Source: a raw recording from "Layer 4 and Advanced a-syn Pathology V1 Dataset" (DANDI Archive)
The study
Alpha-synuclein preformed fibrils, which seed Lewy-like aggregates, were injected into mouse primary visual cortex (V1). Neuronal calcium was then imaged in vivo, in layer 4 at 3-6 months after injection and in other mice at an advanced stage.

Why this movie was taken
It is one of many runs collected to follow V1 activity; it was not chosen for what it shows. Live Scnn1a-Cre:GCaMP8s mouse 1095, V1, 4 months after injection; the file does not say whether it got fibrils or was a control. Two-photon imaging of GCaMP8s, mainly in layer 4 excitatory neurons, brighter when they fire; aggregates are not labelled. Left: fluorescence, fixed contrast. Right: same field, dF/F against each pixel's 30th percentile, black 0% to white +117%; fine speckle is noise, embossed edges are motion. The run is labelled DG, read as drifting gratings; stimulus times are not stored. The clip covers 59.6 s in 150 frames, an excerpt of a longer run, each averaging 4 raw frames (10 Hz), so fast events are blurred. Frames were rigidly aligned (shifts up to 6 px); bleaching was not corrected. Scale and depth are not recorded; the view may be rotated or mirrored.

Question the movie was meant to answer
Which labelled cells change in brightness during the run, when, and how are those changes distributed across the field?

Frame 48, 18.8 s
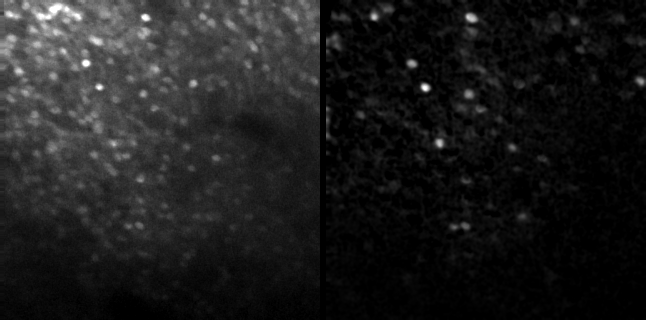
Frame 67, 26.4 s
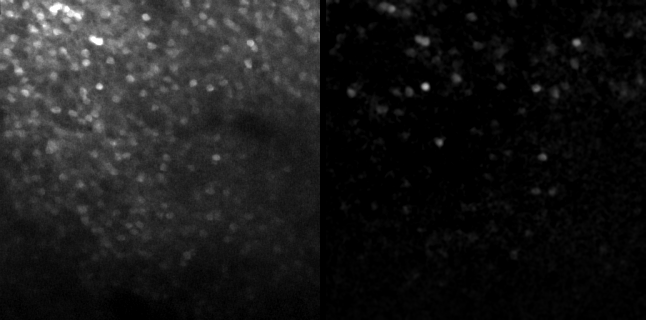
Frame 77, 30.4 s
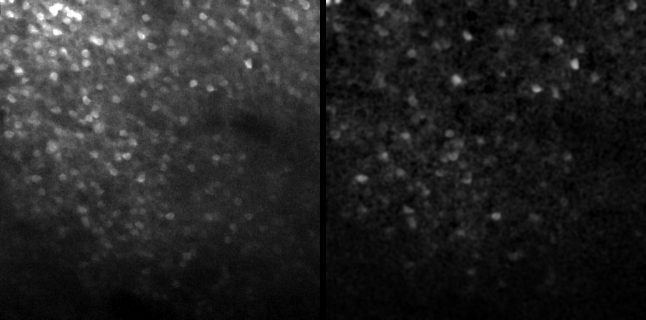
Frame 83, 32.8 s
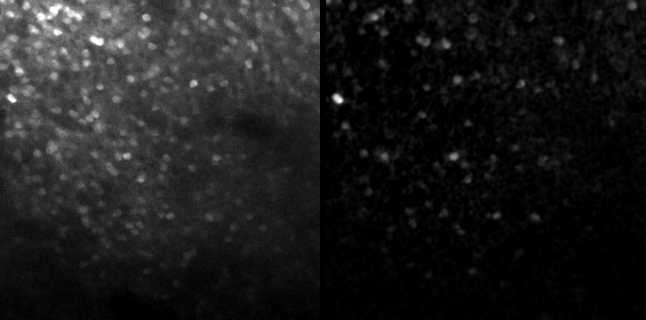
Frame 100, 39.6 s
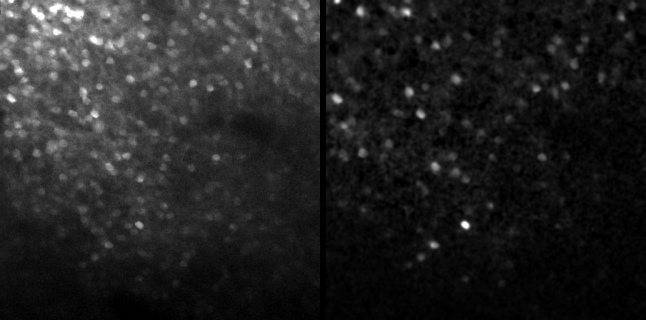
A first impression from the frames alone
One neuron leads in at least four separate episodes, making it a repeatedly active cell rather than several successive leaders. The notes describe separate leaders at 16.8-18.8, 22.8-28.4 and about 47-55 s. By position on the contact sheets these are the same soma. It is also bright at 42.4-43.2 s and weakly visible at 20.4 and 46.4 s. Much of the apparent handover is therefore one neuron returning among quiet neighbours. Inference: it may have broad tuning, high excitability or strong recurrent drive. Hyperactivity near pathology is conceivable, but treatment and aggregates are unknown, and activity is often unevenly shared among healthy cortical neurons.

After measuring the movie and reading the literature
One unusually busy nerve cell keeps relighting
In one minute of film of a mouse's visual cortex, a single nerve cell lit up in four bouts, outshone all others in three of them, and was the most active of 201 cells, a kind of inequality already known for brain cells and matched in part by other recordings of the set.

First, what could not be tested: stimulus times, treatment, aggregates and the rest of the run are unavailable, and the cell was not found in other sessions. The cause of its activity is therefore untested.

Seen: one neuron near (99, 87) is active in four episodes and leads three of them, so the title's "leads in at least four" is too strong. The episodes are 16.4-21.2, 22.8-29.6, 41.6-44.4 and 46.8-55.6 s; in the third it ranks third behind (25, 92), and 20.4 and 46.4 s are a decaying tail and a pre-onset foot. It is one soma: footprints correlate at 0.96-1.00, centroids agree within about 1.3 px, and a dim soma is in focus there when it is quiet. It ranks first of 201 ROIs in mean dF/F and time above 50% (36% of frames), and in 15 of 15 segmentation variants. It is 7th for peak, with clipping, and 2nd for time above noise.

The rank belongs to this excerpt. In the first third it is 46th of 205, then first in the other two. Choosing the window could create the ranking, though not the repeated bouts.

Motion was the most serious rival. Low-variance pixels follow the cell (|r| about 0.8), several onsets and drops fall in frames with large field changes, and silent cells track it slightly beyond chance (on-off SD 0.048, null 95th 0.042). Yet that is far below its own 1.18. The pixel correlation drops to 0.30, at most 0.51, 10 px away from the more variable cells, and similar components track 20-39 cells in four of five other movies. Fast rises and slower falls fit calcium. I keep a small focus contribution open.

"Quiet neighbours" holds locally: one of ten cells within 40 px crossed 0.5 in each episode. Field-wide, 22 of 204 cells correlate above 0.5 (shifted maximum 12), but 18 cells have more partners and only two others rise in all four episodes. A shared state or stimulus is inference.

Dominance is roughly ordinary. One cell leads 27-33 frames in three of five other movies, against 35 here; the lead count passes its independent-shift threshold narrowly here (35 vs 34) and in none of those five. So a busy cell nearly suffices, with a possible slight excess.

The record reports no cells and no paper was found. The nearest opened paper, PMC10952267, already describes few highly active neurons among many slow ones, including mouse V1; only this cell's times are new. Fibril hyperactivity in S1 (PMC8643497) cannot be applied here. Broad tuning, excitability and recurrent drive stay unseparated; the 4 s population rhythm is not matched by its onsets beyond chance.

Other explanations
1. Two or more overlapping somata: about 4%. One footprint; two cells stacked exactly in depth cannot be excluded.
2. Axial or lateral motion as main cause: about 4%. FOR: the first component of low-variance pixels follows the cell (|r| 0.74-0.80); five such components explain 74% of its variance (median cell 40%); field change correlates with its frame-to-frame change (r 0.33) and is high at the 42, 105, 117 and 118 onsets (85th, 83rd, 76th, 98th percentile) and the 49, 139 and 141 drops (95-99th), though low at 58 (24th). Silent cells follow it more than chance: 16% of 68 at |r|>0.4 vs null 95th 9%; on-off SD 0.048 vs null 95th 0.042. AGAINST: that change is far below this cell's 1.18; the map shows discrete cells up and down; 10 px from the more variable cells the first component's correlation falls to 0.30 (strongest of three -0.51), and in 4 of 5 other movies such components also reach |r|>0.6 with 20-39 cells; residual XY shift at most 0.6 px; fast-rise, slower-fall kinetics. Small focus effects are not excluded.
3. Global brightness or neuropil: excluded as main cause; r 0.01 with global raw, -0.04 with population mean; rank holds for neuropil weights 0-1.
4. Gratings contribute: possible, about 50%, untested. Population rhythm about 4.0 s (39% of power), but seven rises show no period beyond chance (R 0.84 vs null 95th 0.90).
5. Shared slow state or ensemble: about 50%. 22 of 204 other cells at r>0.5 (shifted maximum 12), 13 below -0.5; 10 remain after removing five low-variance components (null maximum 1). Against a fixed ensemble: 18 cells have more partners, and only 2 other cells rose in all four episodes. Not separated from focus effects fully.
6. Fibril-linked hyperactivity: about 4%, untested; treatment and aggregates unknown.

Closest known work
NEAREST: PMC10952267 (opened passages): review with a mouse V1 example; firing rates are log-scaled with "a small number of highly active neurons" and many low-rate ones. Same: one cell far above the median. Different: spikes, long recordings. Left as new: only this particular cell and its times, no new kind of behaviour.
PMC8643497 (opened passages): two-photon GCaMP6s in S1, 9 months after striatal fibrils; more frequent and larger transients, higher whisking-linked correlations. Same: seeded synuclein, single-cell calcium. Different: area, seeding site, age, control group; a population effect.
PMC7092962 (opened passages): in mouse V1, responsive fraction and amplitude about double from upper layer 2/3 to layer 4. Same: V1 gratings. Different: no repeatedly dominant single cell in the passages read.
PMC11015011 (abstract only): V1 neurons activated and inactivated by stimuli; resembles the positive and negative partners here, but with known stimuli.
PMC8376248 (abstract only): long-lasting V1 layer 2/3 ensembles.
PMC6971207 (abstract only): longitudinal calcium imaging of V1 layer 4 excitatory neurons.

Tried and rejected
Two-soma test: one footprint. Motion as main cause: a correlation of about 0.8 with low-variance pixels was pursued; those pixels included flanks of active cells, and 10 px away it fell to 0.30 (strongest component -0.51), so reduced, not abolished. Grating locking of onsets: below the chance threshold. Same cell in the mouse's other runs: no match; the control, halves of this movie with a known shift, was recovered exactly. Fixed partner (113,142): r 0.66, two episodes, within the null for the best of all partners (95th 0.69). Segmentation dependence: none in 15 variants; excerpt dependence: present. Duplicate frames: none.

Processing: alignment, smoothing and 4-frame averaging cannot make four separate same-place episodes with an in-focus quiet soma, but averaging blurs onsets and merges events, fixed contrast clips peaks, and choosing 60 s of the run could produce the top rank. It is one plane, so no depth projection is involved.

